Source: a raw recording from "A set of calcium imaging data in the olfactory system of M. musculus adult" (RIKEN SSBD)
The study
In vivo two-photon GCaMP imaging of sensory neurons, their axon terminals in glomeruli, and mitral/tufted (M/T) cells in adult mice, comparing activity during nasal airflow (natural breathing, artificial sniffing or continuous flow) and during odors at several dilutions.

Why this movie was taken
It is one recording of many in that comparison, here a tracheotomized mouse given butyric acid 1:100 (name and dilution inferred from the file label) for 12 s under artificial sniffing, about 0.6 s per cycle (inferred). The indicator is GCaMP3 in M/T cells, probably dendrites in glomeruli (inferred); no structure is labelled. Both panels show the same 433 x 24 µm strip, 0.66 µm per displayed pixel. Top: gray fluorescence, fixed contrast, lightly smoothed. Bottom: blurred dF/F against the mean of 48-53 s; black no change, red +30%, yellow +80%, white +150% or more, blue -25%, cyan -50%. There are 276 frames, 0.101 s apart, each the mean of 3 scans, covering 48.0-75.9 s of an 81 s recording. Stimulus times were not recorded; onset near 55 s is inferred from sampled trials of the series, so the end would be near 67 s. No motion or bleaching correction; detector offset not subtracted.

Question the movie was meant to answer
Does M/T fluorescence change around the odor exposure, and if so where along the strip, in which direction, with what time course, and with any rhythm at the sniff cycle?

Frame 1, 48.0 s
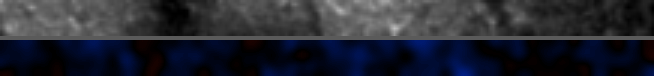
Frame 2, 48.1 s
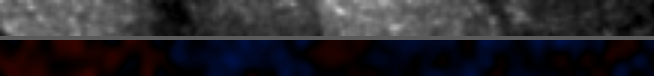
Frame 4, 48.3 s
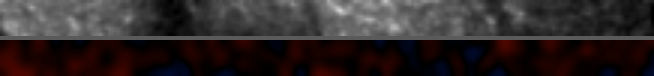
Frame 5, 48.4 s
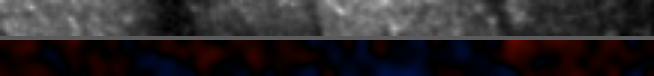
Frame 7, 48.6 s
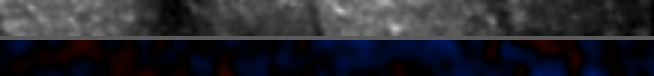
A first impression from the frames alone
The far glomerulus changes its place in the sniff cycle: lagging at rest, leading in odor, level with the middle afterwards. Per the notes' traces, the far territory lags the middle by about 0.04 s at rest, leads it by about 0.1 s in odor and nearly coincides with it in the late pulses. Late pulses of about +30% are close in crest to late odor pulses of about +36%, so response size alone does not easily explain the different timing. Known: stronger odor input generally shortens latency within a sniff. Inference: the late pulses have weak-input timing, as expected of trace odor or airflow drive, so phase may tell what drives the glomerulus when amplitude does not.

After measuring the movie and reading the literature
One glomerulus shifts sniff timing, not by size
In four trials on one strip of mouse olfactory bulb, one glomerulus peaked about a tenth of a second earlier in each sniff during butyric acid than in the similar-sized pulses that returned after the odor, while its weak resting pulses were later still but much less certain in timing.

The tests that would show what drives the late pulses, a sniff pressure trace, blank switching and weaker dilutions, could not be run. What follows establishes timing, not cause, in one glomerulus over four trials.

Under artificial sniffing every responsive territory pulses once per 0.6 s. Against the steady middle glomerulus, with background removed, the far one peaks 107-124 ms early in butyric acid and only 9-28 ms early in the pulses that return afterwards. This holds in 4 of 4 trials. In separate two-sniff windows, 32 of 32 odor windows lie between -148 and -86 ms and 20 of 20 late windows between -71 and +23 ms. The upstroke moves too, and sniff-locked motion is tiny and equal across epochs. Simulated averaging of three scans, with or without a falling baseline, shifts timing by under 2 ms, and changes of calcium decay alone fall short.

Pulse size does not explain this. At matched amplitude odor windows lag by -100 ms and late windows by -8 ms without overlap, although those windows overlap in time and calcium amplitude is not odor input.

The third timing is weaker. Resting pulses are later on average in 4 of 4 trials (44-65 ms), but they are small, nearby background lags similarly, and the value wanders: in two trials it falls to 20 and -9 ms just before odor. Adjacent halves of rest and late differ only at p=0.06. I therefore keep 'odor leads, late does not' and treat 'late differs from rest' as likely but unproven.

The first reader's inference of weak-input timing is not shown. I favour an odor-free response enlarged after the odor (inferred), because the late pulses fade and then grow and the left odor-driven glomerulus stays almost flat. Against this, late timing is earlier than rest and creeps 3-16 ms further toward odor timing in all four trials, as trace odor might give; the first odor sniffs also lead less than later ones. Trace odor remains open.

The nearest paper I opened (PMC4672005) finds larger M/T responses earlier and a median delay of 2.9 ms for threefold dilution. The probable source, Iwata et al. 2017, is about phase coding on an airflow rhythm by its title, but it could not be opened; it may already report the shift from rest to odor. What is left as new is the roughly 100 ms difference between odor and post-odor pulses of similar size. The deciding test is weaker butyric acid and blank air on this strip: a lag near -20 ms with weak odor would favour trace odor.

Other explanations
1. Pulse size alone sets timing (under 5%). For: larger responses come earlier in print (PMC4672005). Against: matched-amplitude windows do not overlap; no amplitude trend within an epoch. Limit: calcium amplitude is not odor input.

2. Trace odor with weak-input timing (about 30%). For: late timing is between odor and rest; a weak residue can act late; a sensitive glomerulus recovering from adaptation may give large pulses; late lag creeps toward odor timing. Against: drive is weak for about 2 s, then grows, while a washing-out trace should shrink; the left odor-driven glomerulus pulses only 1-3%, although it too grows slightly; threefold dilution delays M/T responses by only a median 2.9 ms in awake mice (PMC4672005).

3. Post-odor disinhibition or rebound enlarging and advancing the airflow response (a form of the best explanation). Nothing direct for or against.

4. Artefact of averaging, trend, motion, reference or background (under 3% for odor against late). Simulated fixed-lag pulses with and without three-scan averaging and a decaying baseline give biases under 2 ms, scatter 3-10 ms.

5. Change of calcium decay time rather than drive time. Simulated decay of 0.1 to 0.8 s moves the fundamental by at most 63 ms, short of 98 ms, and the upstroke also moves 70-80 ms: unlikely for odor against late (about 5%), but possible for rest against late.

6. The rest phase is neuropil or noise (about 40%, rest value only): nearby background lags similarly, +22 to +69 ms, and the rest value wanders.

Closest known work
Nearest paper opened: PMC4672005, M/T latency with concentration and adaptation. Same: timing within the sniff changes with stimulus strength and larger responses come earlier. Differs: spikes, awake, threefold dilution delays by a median 2.9 ms, and no post-odor pulses in the passages read. Left as new: about 100 ms between odor and post-odor pulses of the same glomerulus at matched amplitude.

Nearest overall, not opened and no PMC id found: Iwata et al. 2017, Neuron (probable source).

Others opened:
- PMC7378796: sniff-locking of OSNs and M/T cells, cites Iwata; no post-odor phase in passages read.
- PMC12236928: larger glomerular responses start earlier; here timing separates at matched amplitude.
- PMC6397952: M/T cells respond to odor decrements; read out by spike count, not phase.
- PMC3610170: offset responses in awake mice from sniff bursts; here sniffing is regular and artificial.
- PMC13116878: airflow-driven glomeruli, cites Iwata; no phase.
- PMC6597857: artificial-inhalation imaging; passages read do not treat post-odor phase.
- PMC3027679: airflow rate reshapes bulbar responses; no post-odor phase in passages read.
- PMC8369031: adaptation review; no post-odor phase in passages read.
- PMC10957668: mitral and tufted cells fire at different respiratory phases.

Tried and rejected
- Pulse size as cause: rejected for odor against late.
- Moving reference: rejected, at most 27 ms.
- Background bleed for odor against late: rejected; right-hand subtraction enlarges the odor lead. The left-hand mask (64-141 pixels) gave erratic lags, rest 73 to 194 ms and late -1 to -34 ms where usable; judged contaminated by the neighbouring glomerulus and not relied on.
- Unchanged rest plus leftover odor: rejected, conditional on the rest phase.
- Different pixels in late pulses: not supported, r=0.94, weak test.
- Wrong frequency: lags move by at most 4 ms between 1.655 and 1.675 Hz.
- Three-scan averaging and decaying baseline: simulated bias under 2 ms.
- Calcium decay change: cannot give 98 ms, could give much of 75 ms.
- Three cleanly separate states: narrowed, because rest wanders and overlaps late.
- Gap at 67-69.5 s: far lag too uncertain.
- A check failed on a syntax error; rerun as a check.

